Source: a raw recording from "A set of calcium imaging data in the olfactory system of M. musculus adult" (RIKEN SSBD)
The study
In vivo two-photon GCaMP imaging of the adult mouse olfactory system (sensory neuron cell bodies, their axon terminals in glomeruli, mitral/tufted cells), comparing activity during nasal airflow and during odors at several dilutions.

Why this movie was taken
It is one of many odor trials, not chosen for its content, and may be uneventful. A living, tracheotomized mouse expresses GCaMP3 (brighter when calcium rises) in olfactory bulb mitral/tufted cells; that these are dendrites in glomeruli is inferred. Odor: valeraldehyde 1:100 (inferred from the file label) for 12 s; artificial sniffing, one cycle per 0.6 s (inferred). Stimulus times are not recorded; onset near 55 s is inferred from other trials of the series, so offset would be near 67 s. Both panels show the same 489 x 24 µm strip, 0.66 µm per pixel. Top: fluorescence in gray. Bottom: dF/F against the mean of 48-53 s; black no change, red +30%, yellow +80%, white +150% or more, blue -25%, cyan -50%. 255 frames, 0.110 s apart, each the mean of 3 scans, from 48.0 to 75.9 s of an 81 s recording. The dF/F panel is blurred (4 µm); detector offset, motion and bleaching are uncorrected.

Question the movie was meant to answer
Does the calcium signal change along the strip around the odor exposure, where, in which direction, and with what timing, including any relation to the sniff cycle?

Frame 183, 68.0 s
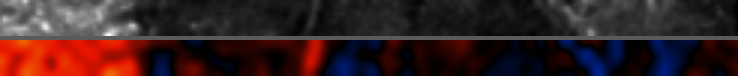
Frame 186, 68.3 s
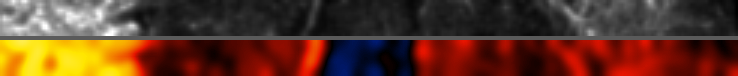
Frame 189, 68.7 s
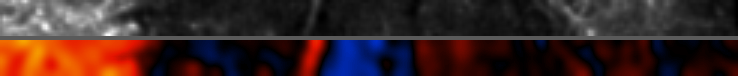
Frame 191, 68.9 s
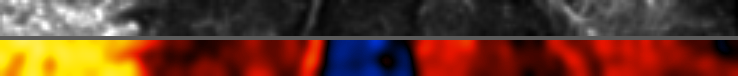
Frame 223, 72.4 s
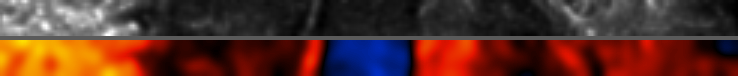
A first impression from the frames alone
An excited territory flips to a sustained low that deepens while its neighbours rebound. This territory and the one past the gap were excited to a similar level by the odor, yet afterwards they move in opposite directions. The rounded one goes from about baseline at 68.0 s to -5% at 68.3 s, -10% at 68.7 s and -10 to -15% through 75.9 s, with sharp borders. The deepening overlaps the rebound of the tuft and of the territory past the gap, which would suit inhibition between glomeruli. Adapted sensory axons that have lost their airflow drive would look the same. The low is shallower at some sniff crests (72.6 and 75.0 s), so some input still arrives.

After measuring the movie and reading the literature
After an odor, one glomerulus dims below baseline
In four of four repeats at one site in one recorded strip, an odor-excited patch of mouse olfactory bulb settled about 9-12% below its pre-odor brightness for at least 8 seconds with a weaker, shifted sniff rhythm, while its neighbour, after a brief dip, stayed bright and pulsed more strongly than before the odor; the cause was not tested.

The tests that would name a cause could not be run: sensory axon calcium, inhibition blockers, no-odor trials, and a measure of residual odor. What follows separates what is seen from what is inferred.

Seen. Glomeruli in this strip pulse weakly at the sniff rate (1.66 Hz) before the odor, and the odor excites several territories. In four of four movies of the same strip, the rounded territory then settles 9-12% below its pre-odor level, with borders within a few pixels, until the movie ends. The territory past the gap dips to near baseline and returns to about +30 to +40%. The two were equally excited early on in the main movie only; in the other three the neighbour was weaker. Drift is under 1 um and pre-odor fluorescence recovers between trials, so bleaching, drift and lasting defocus are unlikely. Blur and averaging could soften borders or shrink the rhythm but not make a 55 um negative patch.

The 'deepening' fits one exponential (0.45-0.48 s) to a fixed floor. Adding a drop at the neighbour's trough is worse in three of four movies and level in the fourth, where the extra term goes upward; a small drop is not excluded. Yet the reader's timing is right: the signal is near zero at the neighbour's trough and goes below baseline only as the neighbour rebounds, in four of four.

The territory's sniff rhythm weakens to 60-74% of its former size and shifts phase. The part out of phase with the tuft falls 79-90%, the in-phase part only 7-20%. The neighbour's rhythm grows about 3-5 fold.

Inferred. I favour partial loss of sniff-driven input, with the low being its missing steady part. A rough model predicts about 10% with no contamination removed, close to observed, but only 5-6.5% once the residual is treated as scatter, less than observed in all four. The residual also exceeds that in the left gap in four of four, so scatter is not shown to explain it. Sensory adaptation is plausible from reduced input behind M/T suppression and peripheral habituation, but untested. Inhibition between glomeruli remains open: slow changes oppose the neighbour in three of four movies, while depth does not follow the tuft's rebound over trials, a weak test with n = 4. Lingering odor and inhibition within the glomerulus are open too.

The nearest paper opened is PMC8059884. What is left as new is one glomerulus, at one site, excited and then low beside a brighter neighbour. The record has no paper and the probable source could not be opened, so it may already plot this.

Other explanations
1) Inhibition from neighbouring glomeruli, the reader's reading (about 25%). For: the sub-baseline part coincides with the neighbour's rebound in 4 of 4; slow co-variation with the neighbour after 69.5 s is negative in 3 of 4 (-0.42, -0.46, -0.84; +0.37 in V9), although shared drift can give this. Against: no second drop is needed (3 of 4 by BIC, the fourth level); over trials the tuft's dF/F rebound falls from 0.67 to 0.30-0.32 without an ordered change of the low. That test is weak: n = 4, and absolute neighbour F hardly varies (tuft 0.517-0.531, right 0.116-0.124).
2) Inhibition within the glomerulus, or hyperpolarization of the M/T cells after firing (about 15%). Not separable here.
3) Residual odor keeping neighbours active and perhaps suppressing this receptor (about 15%). For: neighbours stay strongly sniff-locked, and tuft pre-odor F climbs from 0.27 to 0.37 over trials. No stimulus trace.
4) Motion, bleaching, focus or display artefact (about 2%).
Rivals 1-3 can coexist with lost drive, so the numbers overlap.
First reader's 'some input still arrives': neither shown nor excluded. For: residual exceeds the left gap in 4 of 4. Against: fast correlation 0.81-0.87 with the neighbour and shared phase, as scatter would give.

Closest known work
Nearest opened: PMC8059884 (passages). M/T calcium suppression nearly always accompanies lowered glutamate input, attributed to reduced sensory or external tufted drive. Left as new here: one glomerulus first excited by a 12 s odor and then low for at least 8 s beside a brighter neighbour, in 4 of 4 repeats of one site.
PMC4585128 (passages): a 30 s odor lowers later M/T glomerular responses for minutes, mainly through peripheral adaptation. Differs: later odor pulses, not the baseline between odors.
PMC3578271 (passages): ON, OFF and INHIBITED juxtaglomerular cells and glomeruli; no lasting low after excitation in the passages read.
PMC6597857 (passages): clean-air-driven and clean-air-suppressed tufted cells; residual odor after stimulation (supports rival 3).
PMC7198493 (passages): odor or mechanical stimulation silences OMP-null sensory neurons; a mechanism lead only.
PMC3610170 (passages): sniff-driven M/T glomerular signals and habituation.
PMC7335155 (passages): antagonism in sensory neurons. PMC4219419 (passages): slow modulation of mitral responses. PMC8474650: searched for undershoot terms, no match, not read further.

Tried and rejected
Rejected as main cause: bleaching, lasting focus loss, lateral drift, saturation, repeated frames. Withdrawn after a check: my first statements that the territory mostly stops following sniffs, and that its residual matches the dark gap; 60-74% of the amplitude remains and it exceeds the left gap in 4 of 4. Also withdrawn: 'the fall begins before the rebound' as evidence against inhibition, because the sub-baseline part comes with the rebound. Not needed but not excluded: a second drop at the rebound. Trial-to-trial depth shows no ordering with tuft rebound or prior excitation, n = 4. One literature search was refused.
Could projection, averaging or excerpting produce it? The 4 um blur can mix light across borders and soften them, and the mean of 3 scans slightly reduces sniff amplitude, equally before and after. Neither makes a negative patch 55 um wide. The reference is the mean of 48-53 s, so the low is relative to a sniffing baseline; without the rest of the 81 s recording, slower baseline changes and recovery within a trial are unseen. The offset affects depth, not sign.

